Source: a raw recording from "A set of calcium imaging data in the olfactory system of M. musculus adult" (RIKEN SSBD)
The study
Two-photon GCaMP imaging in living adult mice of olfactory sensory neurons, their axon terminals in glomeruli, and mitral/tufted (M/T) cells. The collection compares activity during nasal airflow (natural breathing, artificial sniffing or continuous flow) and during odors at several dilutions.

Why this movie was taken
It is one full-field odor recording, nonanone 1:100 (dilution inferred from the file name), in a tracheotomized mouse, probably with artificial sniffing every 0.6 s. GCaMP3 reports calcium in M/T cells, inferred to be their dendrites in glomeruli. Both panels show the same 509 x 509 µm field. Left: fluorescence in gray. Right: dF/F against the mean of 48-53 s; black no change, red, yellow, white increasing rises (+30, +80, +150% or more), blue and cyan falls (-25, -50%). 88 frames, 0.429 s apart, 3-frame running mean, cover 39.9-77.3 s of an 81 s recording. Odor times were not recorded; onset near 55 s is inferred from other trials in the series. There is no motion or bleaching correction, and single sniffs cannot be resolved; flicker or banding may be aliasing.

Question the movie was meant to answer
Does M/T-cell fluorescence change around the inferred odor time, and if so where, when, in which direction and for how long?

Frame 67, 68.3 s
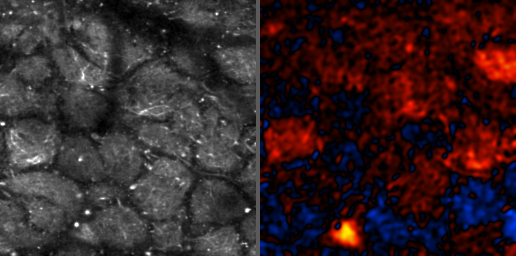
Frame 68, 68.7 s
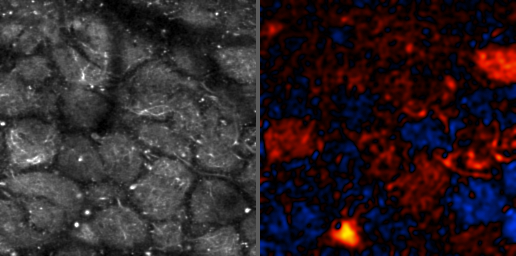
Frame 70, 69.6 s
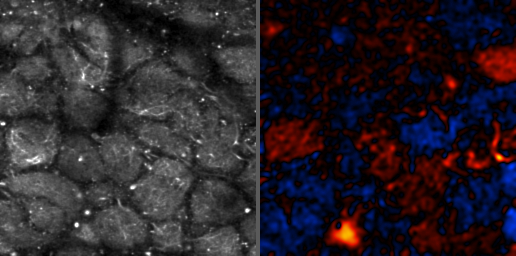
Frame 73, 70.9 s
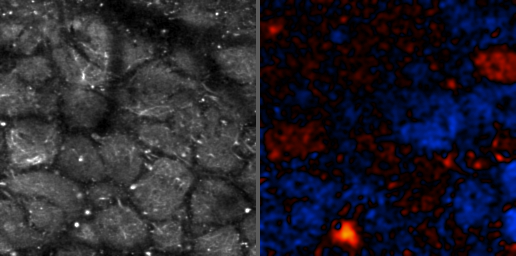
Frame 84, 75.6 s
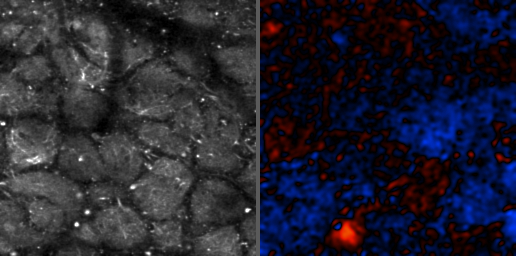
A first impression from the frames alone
Former responders fall below baseline for at least eight seconds, and undershoot depth does not follow response size. Seen in frames: when the shared response ends, the inner broad domain sinks to about 9-12% below reference and is still there at 77.3 s. The outer broad domain and pear-shaped glomerulus peaked at about 120-140% and return only to about reference or slightly below. The notes report the same undershoot in the same tufts in a repeat trial. The still-active holdout lies between the undershooting far-corner pair and the edge glomerulus, so this is not one spreading dark patch. Inference: a local after-effect removes resting drive through interneuron inhibition, intrinsic after-hyperpolarization or reduced sensory release. Cytosolic acidification of the sensor or vessel dilation after strong activity could also lower fluorescence, but both would be expected to be deepest in the strongest responders unless local tissue differs.

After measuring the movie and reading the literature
Some odor-driven glomeruli end dimmer than they began
In two trials of one odor in one mouse, five of seven boxed glomerular domains that responded for the whole odor period were clearly dimmer afterwards than before it for at least six to nine seconds, and the strongest responders did not dim the most; what causes the dimming is untested.

Mitral and tufted cells spread tufts in glomeruli, where sensory axons excite them. Here a strong odor drives a group of tufts for about 12 s. Do they then go below where they started, and do the strongest responders go lowest?

What is missing comes first. There is no blank trial, no calcium-insensitive channel, no depth record and no second odor or mouse, so the cause is untested.

What is seen is secure within those limits. Of seven domains that stay active until the shared response ends, five are more than 4% dimmer afterwards in both trials, by up to 12-13%. Outer broad, a strong responder, falls 3-4%; the pear, the strongest, is not secure, falling about 1% against the last two seconds before onset. Automatic parcels give 9 of 14, 12 of 20 or 17 of 30 falling in both trials, while no pre-odor window falls as far. The two trials' maps agree (r = 0.74), though a southwest patch does not repeat.

The first reader's list mixes two events. The round glomerulus and lower edge responder fall below reference while their neighbours are still active, at 62-67 and 58-59 s.

Among nine undershooters depth does not follow peak or integral. Across all 19 boxes a weak opposite trend exists (p 0.07-0.09), and slow sensor decay could hide an undershoot in the strongest responders.

In-plane drift, bleaching, the colour map and the running mean do not produce the falls. Focus is less settled. Drift persists through the second trial's plateau, and the deepest-falling domains lose the most fine contrast (rho +0.68 and +0.93). Dimming tufts over a steadier background would do the same, and neighbours that brighten, corners that keep their contrast and a pear that gains it argue against simple defocus. An axial shift, pH or vessel change remains possible.

I favour a local loss of resting drive, at about 60%. One exploratory result points to a floor: domains that fluctuate more before the odor fall further, even across trials (nine domains, rho -0.70 and -0.75; leave-one-out -0.57 to -0.79). It was found after looking, is not significant over all 19 boxes, and depends on parcel number.

Suppression whose detection depends on resting activity is known (PMC6597857). What may be new is a seconds-long fall after excitation in the same tufts, not deepest in the strongest responders. The source paper could not be read. Blank trials, a second fluorophore and single-sniff airflow recordings in these glomeruli would decide.

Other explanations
1. Odor-locked focus or tissue movement (about 18%). For: lateral drift of 0.2-0.4 px in both trials, persisting through the trial 6 plateau (x 0.35 at 71-74 s) and returning in trial 5 (y 0.33 after 74 s). Deeper-falling domains lose more fine contrast relative to brightness (inner -10 / -11%, edge -23 / -25%; rho with level +0.68, p 0.04, and +0.93, p 0.0002). That fits defocus, but also tufts dimming more than the diffuse background. Against: measured in-plane drift applied to the reference gives only -0.4 to +1.3%; fine structure still correlates 0.94-0.98 in the five secure domains except corner right at 0.92 / 0.94; corners fall with little or no contrast loss and pear gains contrast (+21 / +35%); neighbours change in opposite directions; the domains cross zero at different times. Axial shift is not excluded.
2. Sensor pH or vessel dilation (about 13%). For: reversible, domain-shaped, no control channel. Against: among undershooters depth does not increase with peak or integral, though this is a small sample and tissue may differ.
3. Slow decay hiding an undershoot in the strongest responders: would not remove the falls but could create the lack of a size relation. Pear crosses last and is still falling (-0.38 / -0.19%/s). Not excluded.
4. Bleaching (under 3%): baselines recover before trial 6.
5. Reference-window bias or slow decline (under 5% for inner and edge): changes inner by 1-2 points and edge by less; explains much of pear and part of the lower edge responder.
6. Processing: the 3-frame running mean (1.3 s) and blur cannot make a fall lasting 6-9 s, nor can the excerpt, but the mean blurs crossing times by about a frame, the detector offset shrinks percentages, and the 77.3 s cut makes duration a lower limit.

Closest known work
Nearest opened: PMC6597857 (passages), GCaMP6f in M/T cells under artificial inhalation. Same: fluorescence falls below baseline, and detecting it 'was clearly dependent on baseline activity levels in individual cells'. Differs: single cells, suppression linked to each inhalation. Left as possibly new: a seconds-long fall after strong excitation in the same tufts, not deepest in the strongest responders, and deeper where resting fluctuation is larger.
PMC8059884 (passages): sparse M/T suppression, often with glutamate below baseline, scored from odor onset to 0.5 s after offset. Same: reduced excitatory drive as a cause. Differs: not an after-effect of excitation.
PMC11908152 (passages): excited and suppressed M/T glomeruli across concentrations; post-odor undershoot not seen in passages read.
PMC4585128 (passages): habituation of later responses from reduced peripheral input, not resting level.
PMC4463813, PMC8982644 (abstract openings only): mitral-cell after-hyperpolarization; time scale not checked.
PMC4219419, PMC5719977, PMC8127944, PMC4672005, PMC3610170, PMC8275716 (keyword passages): no matching statement found.
Patterson et al. 2013 (odor afterimage; cited in PMC4672005) is a likely close relative, not opened.

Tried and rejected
In-plane drift as cause: too small. Colour-map artefact: gray panel agrees. Duplicate movies: no, pre-odor frames correlate 0.13. Bleaching: baselines match between trials. My earlier argument that drift reverses before the plateau: withdrawn, it holds only briefly in trial 5 and not in trial 6. Sharpness as a focus test: not decisive, and it came out partly against the calcium reading. Block-level correlation of depth with pre-odor SD (rho -0.43 / -0.49): not relied on, blocks are not independent and shot noise enters. Within-box correlation of fall and peak: mixed, not used.

